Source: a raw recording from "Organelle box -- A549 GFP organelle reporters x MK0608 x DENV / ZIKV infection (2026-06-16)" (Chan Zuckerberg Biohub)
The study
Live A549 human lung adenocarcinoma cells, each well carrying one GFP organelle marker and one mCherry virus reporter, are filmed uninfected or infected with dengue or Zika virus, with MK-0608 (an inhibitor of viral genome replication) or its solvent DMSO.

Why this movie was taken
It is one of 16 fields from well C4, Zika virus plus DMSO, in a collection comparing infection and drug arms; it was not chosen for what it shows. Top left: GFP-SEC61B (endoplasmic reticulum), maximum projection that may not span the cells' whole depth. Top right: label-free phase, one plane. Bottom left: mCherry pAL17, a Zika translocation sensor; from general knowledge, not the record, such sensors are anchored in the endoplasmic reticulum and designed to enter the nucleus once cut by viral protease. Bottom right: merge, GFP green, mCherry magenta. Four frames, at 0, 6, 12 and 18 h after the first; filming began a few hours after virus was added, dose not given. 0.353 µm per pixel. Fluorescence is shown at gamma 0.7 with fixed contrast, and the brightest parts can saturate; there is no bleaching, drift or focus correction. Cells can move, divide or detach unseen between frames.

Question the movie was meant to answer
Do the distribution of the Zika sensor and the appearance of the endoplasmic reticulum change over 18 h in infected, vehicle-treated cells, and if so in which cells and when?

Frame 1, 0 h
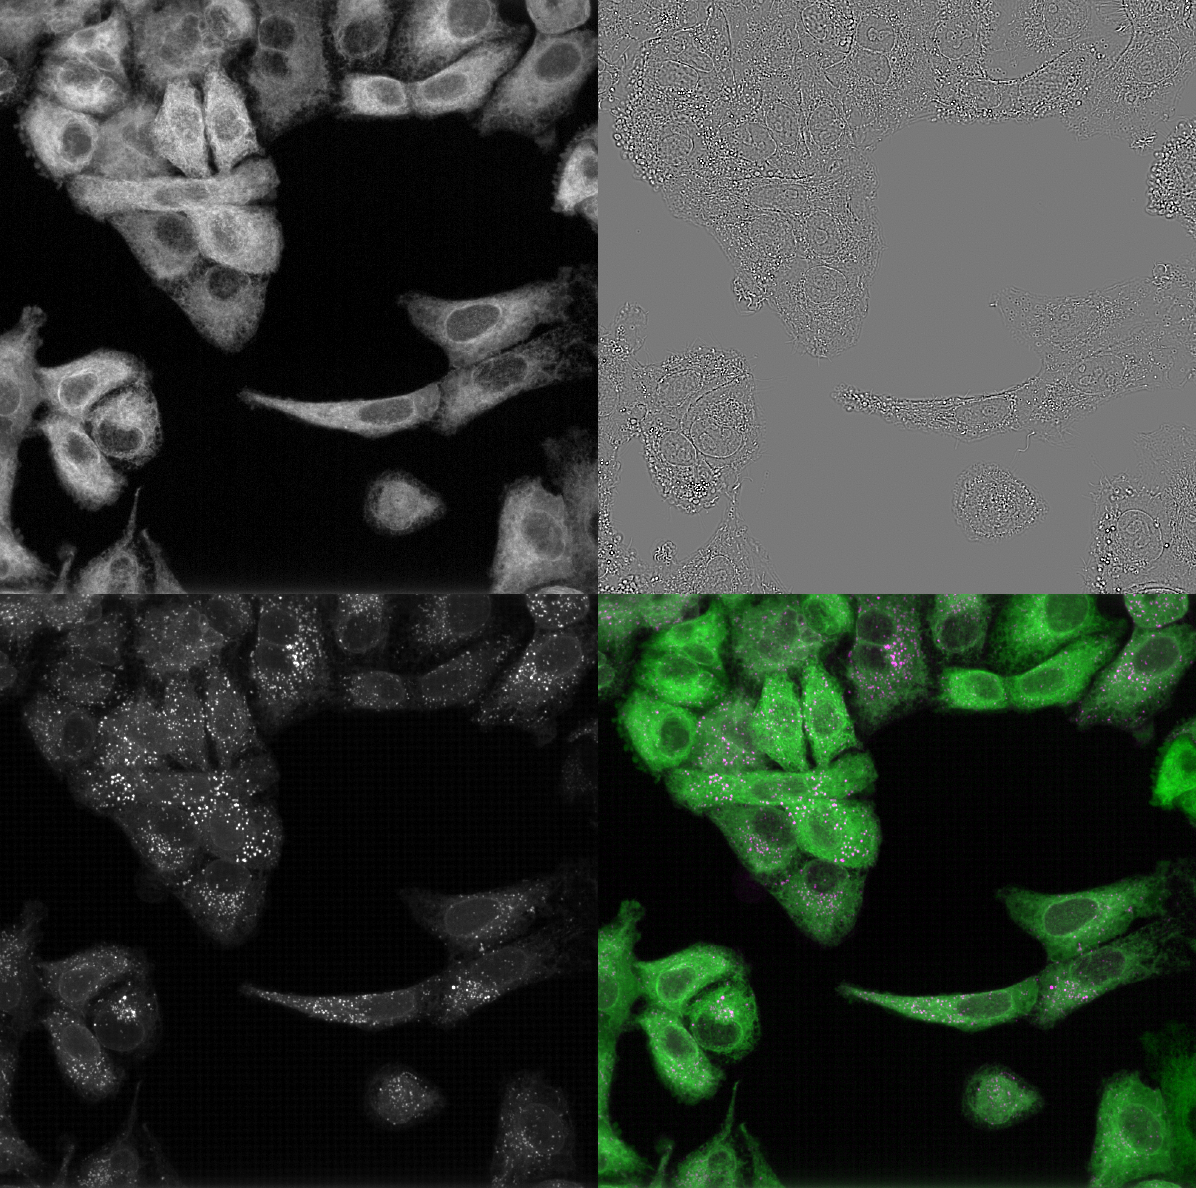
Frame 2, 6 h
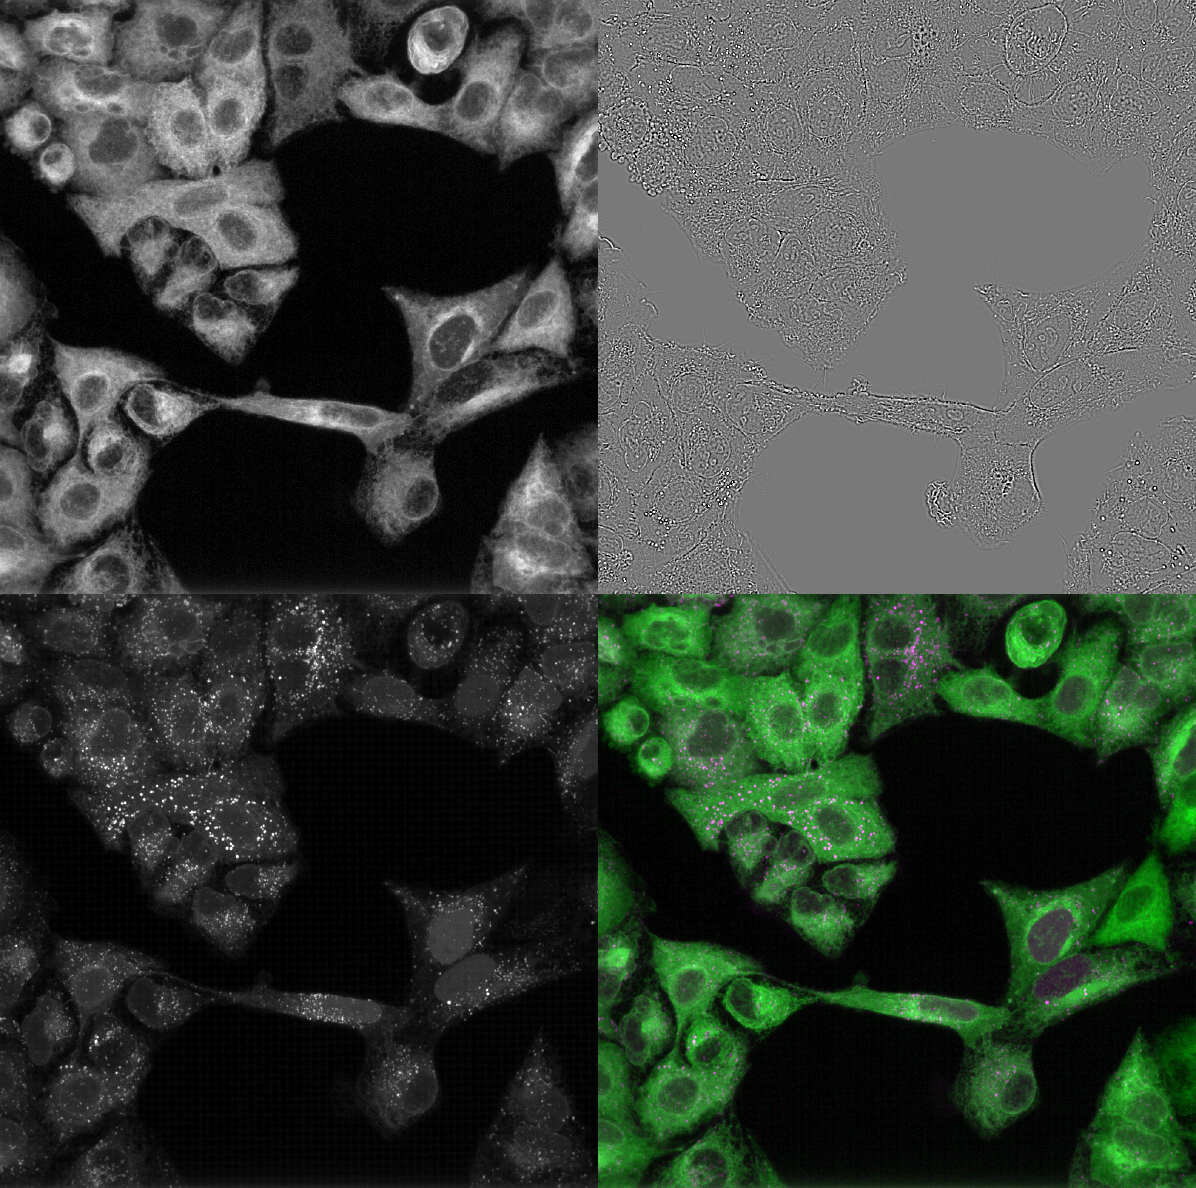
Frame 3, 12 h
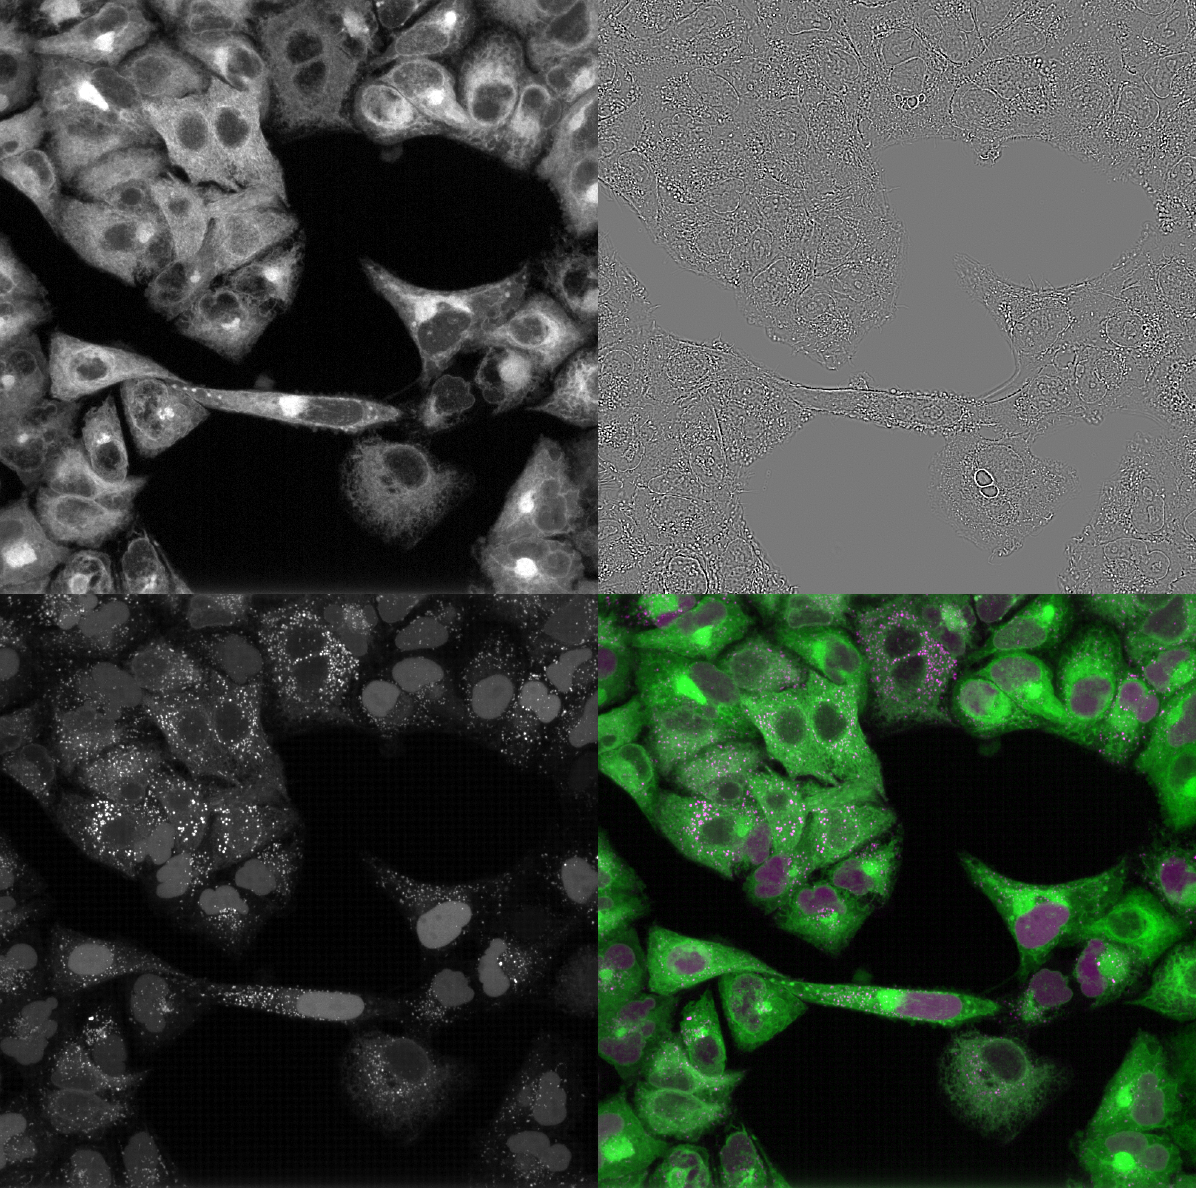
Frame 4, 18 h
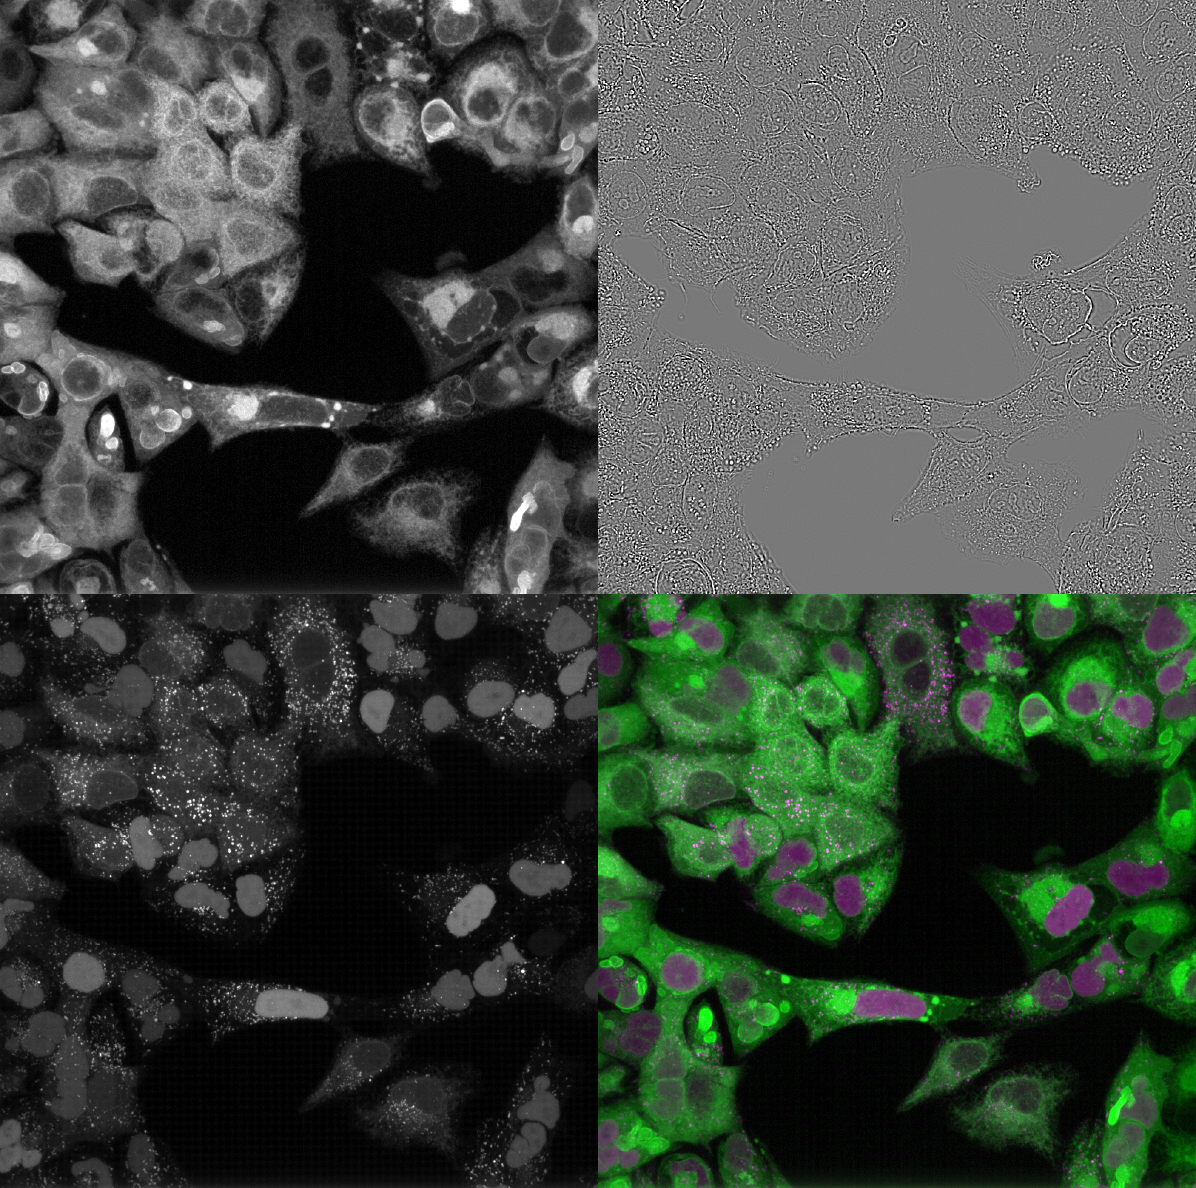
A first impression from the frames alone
A coherent patch of sensor-negative cells persists while nearly all surrounding cells convert. Seen: central island cells keep nuclei without sensor enrichment and mostly spread ER to 18 h, while tip cells directly touching them are clearly nuclear-positive from 12 h. The patch appears to keep proliferating, because smaller negative cells replace the close-set pair. Inference: crowding or restricted virus access, a shared lineage with low entry or strong innate response, or interferon protection. The spread ER argues against a merely silent sensor. Cells outside the packed zone are negative too, and another field of this well has positives inside a packed island, so density alone is insufficient.

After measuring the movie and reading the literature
A cluster of cells escapes Zika conversion
In one Zika-infected field, 36 of 56 nuclei took up a virus sensor within 18 hours while a patch of 12 neighbouring cells did not, and because 11 of the 12 seem to descend from only seven starting cells, shared ancestry plus chance may explain the patch, though this is not proven.

What could not be tested comes first: there is no viral antigen or RNA, so 'sensor-negative' is not 'uninfected', and with frames 6 h apart family links are inferred.

The Zika sensor is tethered to the endoplasmic reticulum and should enter the nucleus once viral protease cuts it (record; design as in PMC5850402). At 18 h 36 of 56 nuclei in this field are positive. Twelve neighbouring cells in the upper island are not. Their nuclear/cytoplasmic ratio is 0.89, 0.67, 0.67, 0.92 over the four frames, within the uninfected range, while the touching tip cells go 0.58, 0.76, 2.04, 2.92. The patch keeps cytoplasmic sensor and evenly spread ER. So the observation stands, except that 'nearly all surrounding cells' is too strong: 8 more negatives lie elsewhere, and three positives interrupt the patch. Projection may distort single overlaps but not this contrast.

Is it a patch beyond chance? In this field yes, nominally: largest connected negative cluster 9 against 4 in shuffles, p=0.014. In three other fields of the well, no: p=0.41, 0.21, 0.77. The field was chosen because the patch was noticed.

Kinship may account for it. Two bright cells become four, a long and a pale cell seem to divide, and the tip's four positives come from two founders. Nine of ten inferred sister pairs share a fate, against 61 of 99 non-sister pairs at similar distance; the pairs were chosen after outcomes were known. Keeping one daughter per sibship removes the cluster excess (9 to 2-3 cells; median p 0.44-0.90), but this loses power by construction and varies with the daughter kept.

Several measurements disagree. One sister pair is discordant. The main field shows no nearest-neighbour excess (p=0.47), yet keeps one at neighbours 3-6 (p=0.006), which a four-cell sibship or a real territory would both give. The ER difference between negatives and positives was not reproduced in the other three fields.

Crowding is not supported by a coarse neighbour count in any of four fields. Interferon protection is plausible in A549 (PMC7290589) but has no readout here. A heritable state is possible, since patch and tip founders already differ at 0 h, on 7 and 2 cells.

The nearest paper, PMC5850402, already shows reporter-negative A549 cells persisting beside positive ones. What may be new is only their arrangement by apparent family, in one field. The observation is real; I put about 50% on incomplete infection with shared ancestry. Continuous tracking with antigen staining over all 16 fields would decide.

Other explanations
1. Chance placement of negative founders without a role for kinship (about 17%). For: one patch in 4 fields, and this field was chosen for it. Against: largest cluster p=0.014 within the field, not corrected for that choice.
2. Heritable low susceptibility or innate state (about 12%). For: patch and tip founders already differ at 0 h (ER unevenness 1.63 against 2.35; nuclear sensor 106 against 48; only 7 and 2 cells). Against: founders in the patch look different from one another; no molecular readout.
3. Interferon-protected neighbourhood (about 8%). For: interferon restricts Zika in A549 (PMC7290589); neighbours 3-6 excess in this field. Against: positives touch and interrupt the patch; no such patch in 3 other fields.
4. Crowding or restricted access (about 7%). Against: neighbours within 70 px 2.2 (negative) and 1.9 (positive), p=0.38; p>=0.16 in all 4 fields. The count is coarse and not validated on a known positive; covered area was 0.90 against 0.83 here.
5. Silent sensor or late infection (about 6%). Against silent: cytoplasmic sensor is high. Conversion after 18 h is not excluded.

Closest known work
Nearest: PMC5850402 (opened, passages read): ER-tethered NLS-GFP Zika protease reporter in A549 clones, filmed live. Same: nuclear conversion from about 8-9.5 h; reporter-negative cells persist and survive beside positive ones. Differs: no spatial clustering or kinship analysis in the passages returned. Left as possibly new: only the arrangement of negatives by apparent sibship, from one field.
PMC9640912 (opened, passages): dual ER/infection reporter for dengue; nuclear signal correlates with perinuclear ER signal; no patch analysis in passages read.
PMC10754076 (opened, passages): Zika gathers ER into perinuclear clusters, uninfected cells keep continuous ER.
PMC7290589 (opened, passages): interferon strongly restricts Zika in A549; bulk assays.
PMC6039982 (abstract only): correlated toxin fates within A549 pedigrees; no virus.
PMC5676043, PMC6570482 (abstracts only): cell-to-cell variability in herpes simplex infection.

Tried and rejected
- Display, bleaching, drift or focus: cannot make touching cells differ within one frame.
- Projection: GFP is a maximum projection (mCherry projection not stated). Overlap could create single features, such as the GFP blob at (145,235) at 12 h, probably from the overlapping tip cell, and cytoplasm over a nucleus can raise its N/C; it could not plausibly turn 181-233 nuclear units into 92 over 12 cells. No averaging or cropping of cells was involved, but 6 h sampling could hide transient conversion and wrong lineage links.
- Sensor-null cells: not the explanation for the patch; a few GFP-only cells elsewhere were mostly left out.
- Density: no difference by a coarse count.
- ER clumping as a second infection readout: works in the main field only.
- Pooled neighbour test: Fisher p=0.004 (neighbours 1-4), 0.0098 (2-5), 0.11 (3-6); fields may overlap, so not taken as independent proof.
- My earlier claim that the excess is sister-scale in every field was dropped: it fails at k=1 in the main field.

